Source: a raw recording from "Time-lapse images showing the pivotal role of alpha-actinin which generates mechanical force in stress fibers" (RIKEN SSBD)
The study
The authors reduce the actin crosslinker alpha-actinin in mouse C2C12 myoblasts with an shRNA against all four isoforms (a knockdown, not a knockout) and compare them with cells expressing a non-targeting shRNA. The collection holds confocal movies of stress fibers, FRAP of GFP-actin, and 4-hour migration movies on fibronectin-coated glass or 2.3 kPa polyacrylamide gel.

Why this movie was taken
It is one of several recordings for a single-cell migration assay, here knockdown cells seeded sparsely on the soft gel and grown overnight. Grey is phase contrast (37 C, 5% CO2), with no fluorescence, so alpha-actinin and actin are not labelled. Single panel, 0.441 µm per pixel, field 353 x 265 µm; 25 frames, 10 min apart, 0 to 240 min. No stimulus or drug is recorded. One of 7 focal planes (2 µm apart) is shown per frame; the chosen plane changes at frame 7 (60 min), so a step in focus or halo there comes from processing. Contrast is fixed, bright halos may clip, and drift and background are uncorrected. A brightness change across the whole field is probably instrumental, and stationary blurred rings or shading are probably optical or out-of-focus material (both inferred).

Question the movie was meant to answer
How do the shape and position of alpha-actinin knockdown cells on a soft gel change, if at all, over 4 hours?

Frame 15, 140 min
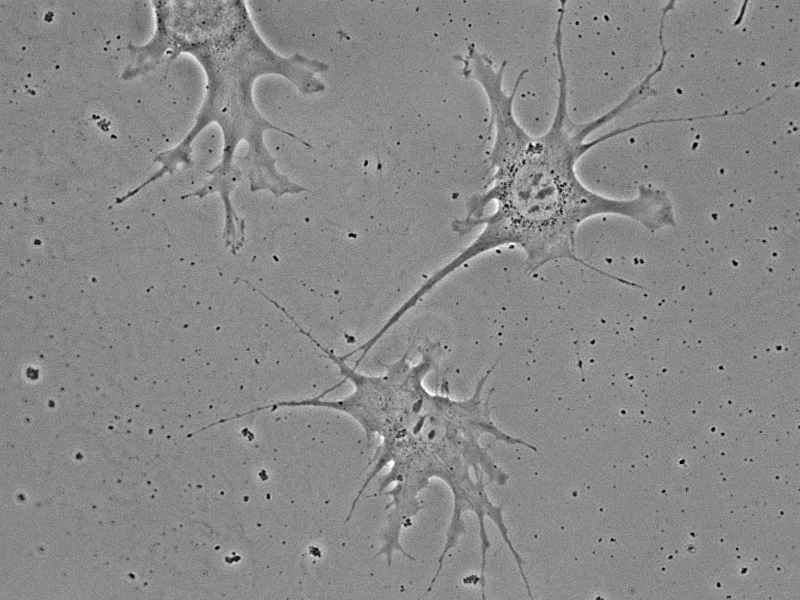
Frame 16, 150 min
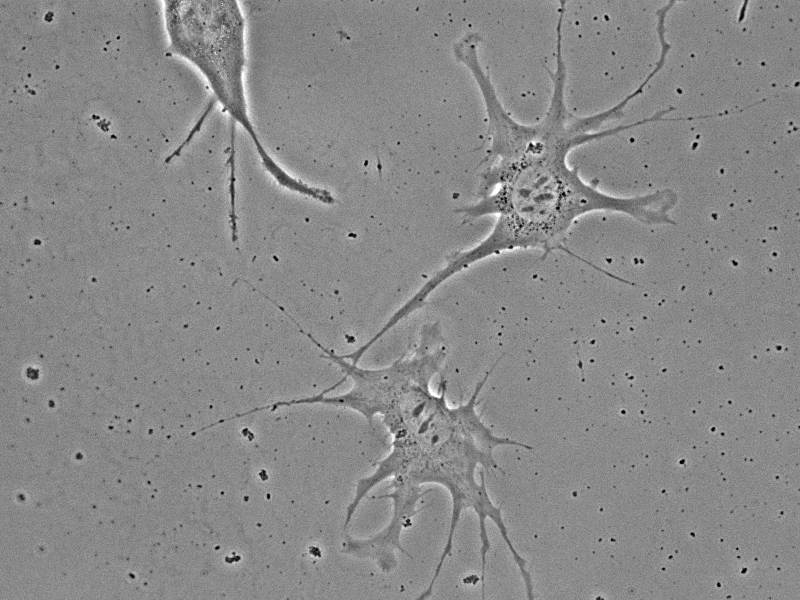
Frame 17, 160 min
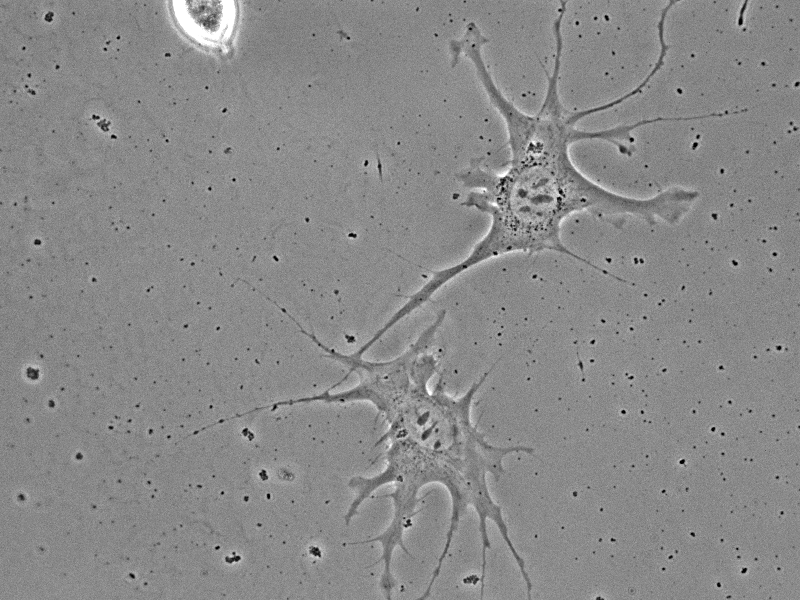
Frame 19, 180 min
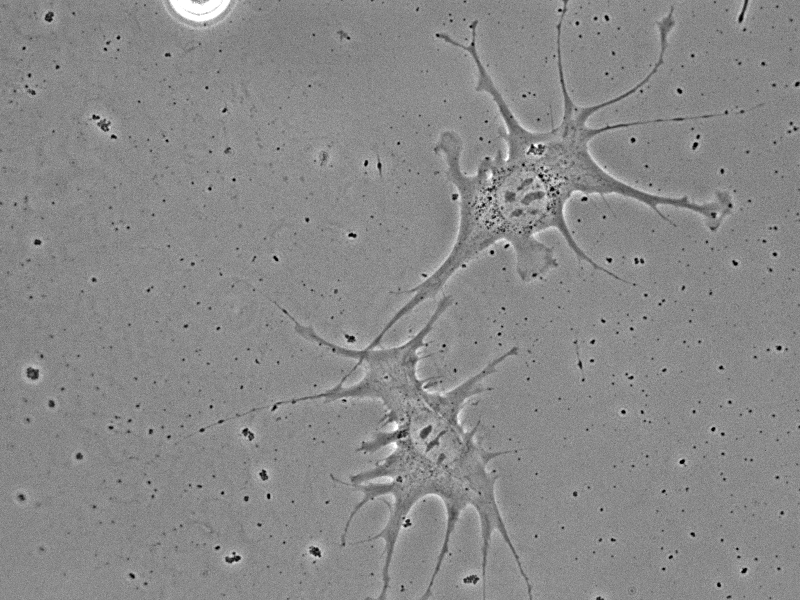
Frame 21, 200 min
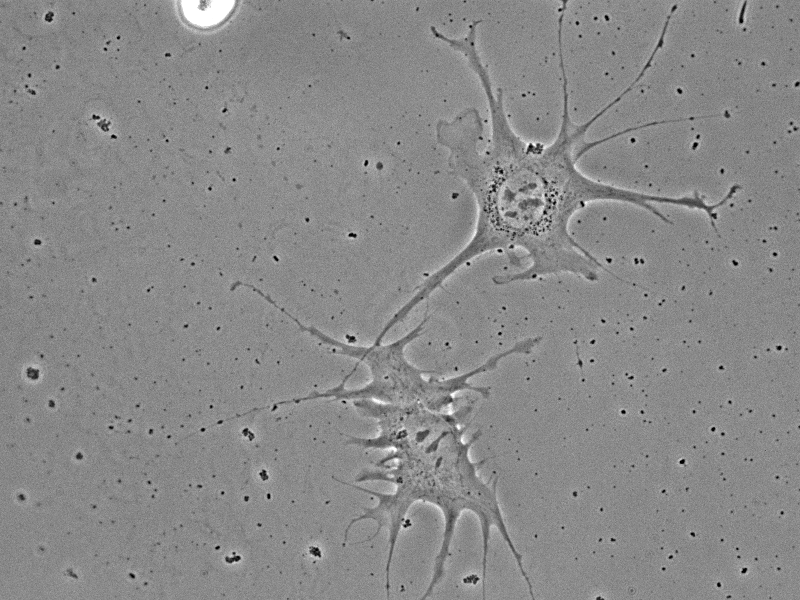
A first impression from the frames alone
Probable mitotic rounding pulls in every arm within about 20 min, leaves no visible retraction fibres, and re-spreading does not follow the old arm paths. Seen: at 140 min the cell is broadly spread with several arms. At 150 min it is a bright taper with two dark strands and one thick arm, and at 160 min all arms are gone, with one tip pulled in by roughly 85 µm in 10 min. No threads remain on the gel. The rounded cell then edges in and out of view (170-210 min), and its 220-240 min lobes form a ragged sheet that does not follow the former arms. Established: many adherent cells keep retraction fibres and some integrin contacts through mitosis, and these orient division and guide re-spreading. The same movie shows interphase arms leaving long threads again and again, so the contrast is within one recording. Inference: adhesion memory may be erased here, perhaps because the gel is soft or alpha-actinin is low. Detachment without mitosis would also look like this.

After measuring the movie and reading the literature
A rounding cell probably leaves specks behind
One muscle precursor cell on a soft gel pulled in its arms and rounded up, and the ground it left looked bare at first, but over the next 50 minutes dark specks appeared in its old outline, so it probably left something behind, and control cells can also lose arms when they round up.

What could not be tested comes first. Cytokinesis is out of view, nothing labels DNA or membrane, the other six focal planes are not available, and I did not separate growth of each speck from arrival at different times.

The event is real, in one cell. A spread knockdown myoblast becomes a taper with three arms at 150 min and a bright ball with none at 160 min; its lowest tip is drawn in by about 81 µm in 10 min. The nuclear region turns mottled before rounding, and the cell spreads again after about an hour. Control cells show the same mottling and then divide, so mitosis is likely but inferred.

The claim of erased adhesion memory is not supported. First, the gel is probably not left clean. It looks bare at 160 min, but specks then appear where the cell had been: 16 appear and none vanish at the strictest threshold, about 15 times the density elsewhere, falling to 6.6 and 3.9 times at lower thresholds. In frames not used for choosing sites, mean contrast goes from -4.3 at 170 min to -17.6 at 200 min and ends at -15.8, while old debris stays constant. Focus, gain and drift therefore do not explain it, and the frames are single planes, not projections. Specks were found in two of three events tested; one control showed no excess. Membrane residue is my inference; debris settling or sticking there remains possible.

Second, whether re-spreading ignores the old arms cannot be told. My overlap measure is uninformative because its window lies mostly inside the filled footprint, spreading had lasted 20 min, and most of the cell is hidden.

Third, the comparison movies weaken a link to knockdown or gel. One other knockdown cell kept two of three arms through division, and its daughters first spread along them. In both control movies a front was lost on rounding while a tail stayed. Against my reading, none of these cells lost every arm as this one did; with so few cells, a weaker effect stays open.

Retraction fibres as memory, and their severing, are known (PMC7614879), as are beads on broken fibres (PMC11473597) and vesicles from apoptotic footprints (PMC12528690, a check, the nearest paper opened). The source paper was not reachable; the record is silent. What may be new is only slow speck appearance after a non-dying cell rounds, in one event.

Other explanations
1. Detachment or interphase rounding (about 15%). For: cytokinesis unseen; detaching HeLa cells round up similarly and also leave retraction fibres (PMC10165398). Against: mottled nucleus before rounding, spontaneous re-spreading.
2. Apoptotic retraction (about 3%). For: apoptotic cells leave a footprint that rounds into about 2 µm vesicles (PMC12528690). Against: smooth round cell, renewed spreading.
3. Debris settling from the medium, at random or caught on a sticky footprint (about 25%). For: specks appear and vanish field-wide, and staggered arrivals would give the same rising mean. Against random settling: 4-15 times higher density inside the footprint. Capture by residue is not excluded.
4. Focus, gain or drift. Against: plane fixed after frame 7 by the record, static debris contrast constant, drift at most 0.1 px.
5. Threads in another plane or below phase-contrast resolution. Not excluded. A faint streak near (245, 90) in frames 17-18 may be one; not quantified.
6. Knockdown or soft-gel erasure of memory (about 5-10%). Against; for: no comparison cell lost every arm.

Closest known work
Nearest opened: PMC12528690 (passages): apoptotic cells leave a thin membrane footprint that rounds into about 2 µm vesicles over tens of minutes to hours. Same: discrete bodies emerging in a vacated footprint. Differs: dying, labelled cells; here the cell re-spreads and is unlabelled.
PMC7614879 (opened, passages): retraction fibres carry memory of interphase shape; oncogenic Ras severs them and daughters leave the footprint; control cells divide mostly parallel to the substrate on 2-12 kPa gels. Differs: MCF10A, Ras; no specks in the passages read.
PMC10165398 (opened, passages): mitotic and detaching HeLa cells both leave retraction fibres.
PMC11473597 (opened, passages): migrasomes take hours; retractosomes bead along broken fibres within minutes, 50-250 nm; both linked to migration.
PMC9950420 (opened, passages): swellings on retraction fibres grow to several µm.
PMC11776279 (abstract opening only, not opened): large vesicles might come from retracting extremities of cancer cells during mitotic rounding; probably the nearest idea.
PMC11347286 (opened, passages): source group, same cells and gel, other question.
Left as possibly new: only the slow appearance of specks after a non-dying cell rounds, in one event.

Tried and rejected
Thread test by line profile: failed on the visible thick arm, so unusable there. Appear/vanish counts at 4 sd are noisy (28 appear, 16 vanish inside; for frames 24-25, 23 appear and 25 vanish inside). Null of 52 displaced footprints gave mean 0.0 against 18, but the placements overlap heavily and an activity mask was applied only to the null, so I do not rest on it. Control 0204_7 shows no excess (5 appear, 6 vanish). The re-spread overlap of 99% is rejected as uninformative. Bright-pixel counts did not time mitosis. Averaged frames show no continuous threads. Could not be run: other focal planes, per-speck step test, specks in the knockdown division (calls spent). The last search was refused for lack of quota.

